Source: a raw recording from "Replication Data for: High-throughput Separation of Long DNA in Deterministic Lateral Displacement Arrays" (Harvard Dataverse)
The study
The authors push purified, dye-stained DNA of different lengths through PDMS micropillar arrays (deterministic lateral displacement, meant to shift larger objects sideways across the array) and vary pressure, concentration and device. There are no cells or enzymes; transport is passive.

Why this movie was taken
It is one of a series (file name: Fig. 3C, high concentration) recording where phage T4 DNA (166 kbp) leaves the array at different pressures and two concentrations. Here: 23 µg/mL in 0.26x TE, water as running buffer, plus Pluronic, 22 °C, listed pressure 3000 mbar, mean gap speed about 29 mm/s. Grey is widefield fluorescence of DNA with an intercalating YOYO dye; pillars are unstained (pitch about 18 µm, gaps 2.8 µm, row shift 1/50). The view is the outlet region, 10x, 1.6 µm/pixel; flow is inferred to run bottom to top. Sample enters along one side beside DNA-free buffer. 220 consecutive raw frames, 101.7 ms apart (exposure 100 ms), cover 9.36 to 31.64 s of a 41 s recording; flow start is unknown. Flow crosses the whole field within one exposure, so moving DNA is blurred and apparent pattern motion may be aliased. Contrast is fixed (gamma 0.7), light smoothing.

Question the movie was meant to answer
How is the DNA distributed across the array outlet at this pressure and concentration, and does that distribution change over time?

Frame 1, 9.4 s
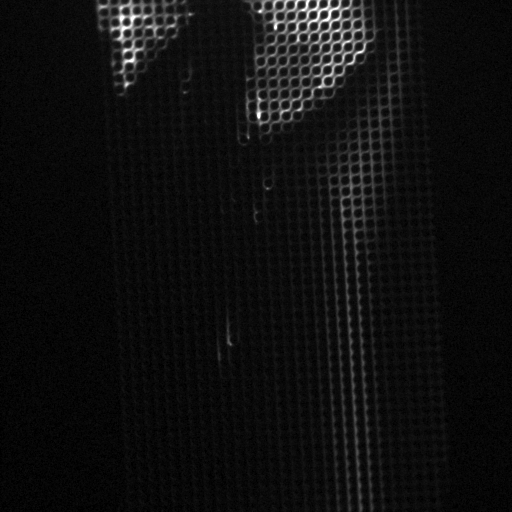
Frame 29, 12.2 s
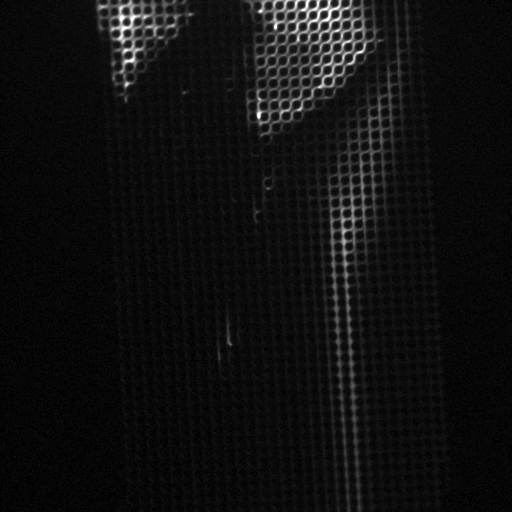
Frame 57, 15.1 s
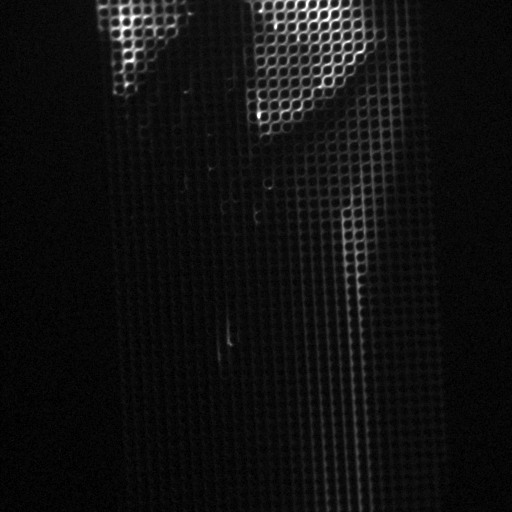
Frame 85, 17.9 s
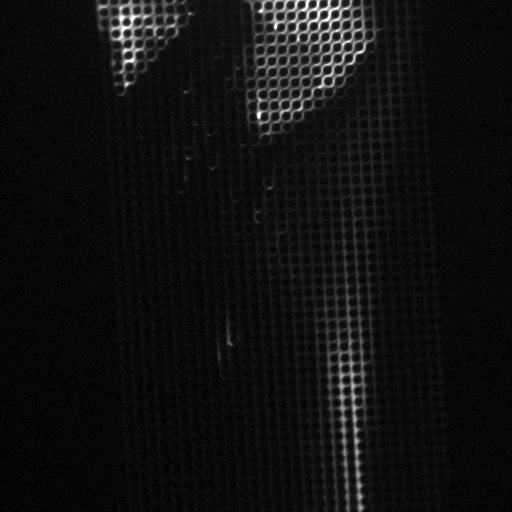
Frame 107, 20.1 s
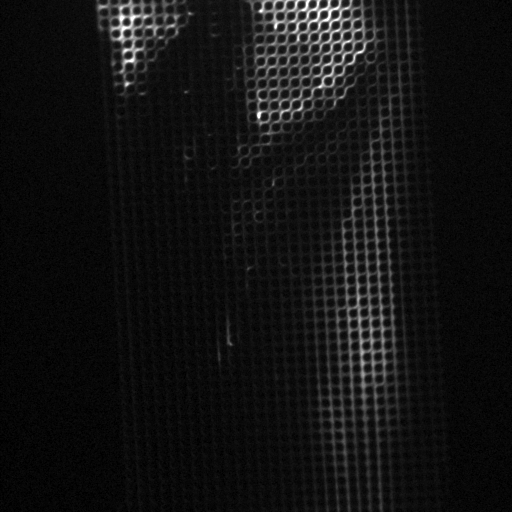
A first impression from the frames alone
DNA travels in two sharply separated flow states whose boundary crawls downstream tens of times slower than the DNA. Seen: straight separate lanes coexist with zones where DNA fills the spaces between pillar rows and joins lanes, for example at 13.1, 17.0, 20.1 and 28.0 s, and the zones step downstream at roughly 0.4-1.1 mm/s. Each exposure fills nearly the whole frame interval, so sharp edges argue against fast aliased pulses. Known: concentrated DNA in other pillar arrays forms large-scale waves attributed to viscoelastic flow. Inference: this is a moving switch between an ordered and a disordered state of stretched T4 coils. Its occurrence in a narrow stream beside DNA-free buffer, at the outlet of a 1/50-shift array, is what deserves attention.

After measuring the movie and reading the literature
Slow bright waves in a fast DNA stream
When concentrated long DNA is pushed fast through a forest of tiny pillars, bright zones where DNA fills the spaces between pillar rows drift downstream about every 1.5 seconds at roughly 1 mm/s, probably slower than the DNA itself, which resembles the elastic flow waves this laboratory has already reported.

Two tests the claim needs come first. DNA speed was not measured in this movie, so 'tens of times slower than the DNA' depends on the listed 29 mm/s. And 'two sharply separated states' is not supported: the bridge-to-throat ratio has two overlapping components without a gap, and fronts are about six rows wide, near the exposure blur.

What is seen is clear. Concentrated T4 DNA runs mostly in separate vertical lanes. Every 1.5 s on average, irregularly, a brighter zone enters from the upstream edge, in which DNA also fills the channels between pillar rows. All 15 of 15 detected zones are bridged, already present at the upstream edge, and move bottom to top; DNA hooked round pillars trails upward, so this is downstream. The speed is about 0.9-1.1 mm/s; single-zone values scatter and differ between methods because delays are only 1-3 frames. Stuck DNA varies by 0.5%, excluding lamp flicker, and the exposure fills nearly the whole interval, excluding aliased fast pulses.

Something does travel faster than the zones. In 56 lane-only frame pairs, signals 248 um apart correlate within 0-1 frames; in zone frames the peak shifts later. Lanes outside the stream share part of the immediate signal, so stray light contributes, but each lane's share of the stream gives the same answer. This sets a bound of about 2.4 mm/s, two to three times the zone speed, and could reflect stress or steering rather than carried DNA. A twenty-fold difference is an extrapolation from slow movies, where DNA moved at about 0.6 of the listed speed.

Zones hold about twice the DNA per length of lanes in the same exposure. The best explanation, inferred, is an elastic flow wave in which DNA builds up between pillars and is shed from row to row. Zones are absent in 4 of 4 other movies, including dilute DNA at 2000 mbar, but none repeats this condition, salt also differs, and the 500 mbar movie of uncertain concentration is unsteady without slow zones. Plugs carried in a partly clogged outlet remain possible.

The source paper already reports the phenomenon for this sample: concentration variations along the stream, inlet pulsing and 'a single wave peak' at the outlet, attributed to viscoelasticity and entanglement. Later papers from the laboratory describe DNA accumulating in vortices between pillars as waves pass, at about 1 Hz in one array. Their main reference could not be read. What remains is a measured zone speed and interval in a narrow stream beside buffer, from one movie.

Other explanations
1. Dense DNA plugs carried at about 1 mm/s because local flow is far below the listed value (clog or wrong pressure): about 12%. For: stuck DNA covers much of the top of the view and the stream bends round it. Against: lane signals cross 248 um in 0-1 frames, unless these are pressure or steering signals; a short clog is unlikely to cut flow about 20-fold in a 23 mm array (inference).
2. Upstream supply pulses as a complete alternative: about 5%. All 15 zones are already present at the bottom edge and the paper describes pulsing at the inlet, so an upstream origin is likely; but a supply pulse carried at the listed speed would not move at 1 mm/s. Inlet not imaged here.
3. Back-pressure from clogging and release at the stuck patch: about 6%. Against: 15 of 15 zones move toward the patch, none away from it.
4. Aliased fast pulses: below 2%; the 100 ms exposure nearly fills the 101.7 ms interval.

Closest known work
Nearest: PMC9611613 (opened; source): same sample and device, waves and pulses at inlet and outlet, viscoelastic explanation; no speed or texture analysis in what I read. PMC10603618 (opened in part): lambda DNA at 400 ug/mL in triangular-pillar arrays; waves associated with abrupt DNA accumulation in vortices between pillars, vortices persisting between waves and vanishing as a wave arrives, about 1 Hz in one flow direction. Same: pocket filling and a similar rate (here about 0.7 Hz). Differs: full-width shorter DNA, no buffer stream. PMC10893274 (opened in part): square, hexagonal, disordered and sparse arrays; device-scale waves of higher concentration, accumulation and shedding of DNA, row-to-row cascade in the sparse array. Its reference 11 (Strom, Beech, Tegenfeldt 2023, Lab Chip) was not found in the open collection and not read; it may report wave speed. PMC6368571 (abstract only): elastic waves between two obstacles. Left as new: the measured zone speed (about 1 mm/s), interval and brightness ratio in a narrow T4 stream beside buffer.

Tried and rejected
Aliasing (exposure fills the interval). Lamp flicker (stuck patch 0.5%). Reversed flow: hooked DNA is U- or L-shaped with arms pointing up. Sharp two-state split and sharp fronts: not supported. Raw lane test without stray-light control: off-stream lanes gave lag-0 r up to 0.63, so it was redone with local contrast and lane share. Zone measure on four other movies: none found, while the same lag measure recovered slow transport at 50 and 100 mbar; at the longest spacing of the 100 mbar movie and in the 2000 mbar movie the lag peak is noise. Excerpting and processing: the frames are consecutive raw frames with 0.5 px smoothing and fixed contrast, and no two are identical; gamma was undone before measuring but an unknown pedestal makes brightness ratios approximate. No projection was used. Exposure blur does widen fronts and limits single-zone speeds; it cannot create the zones.

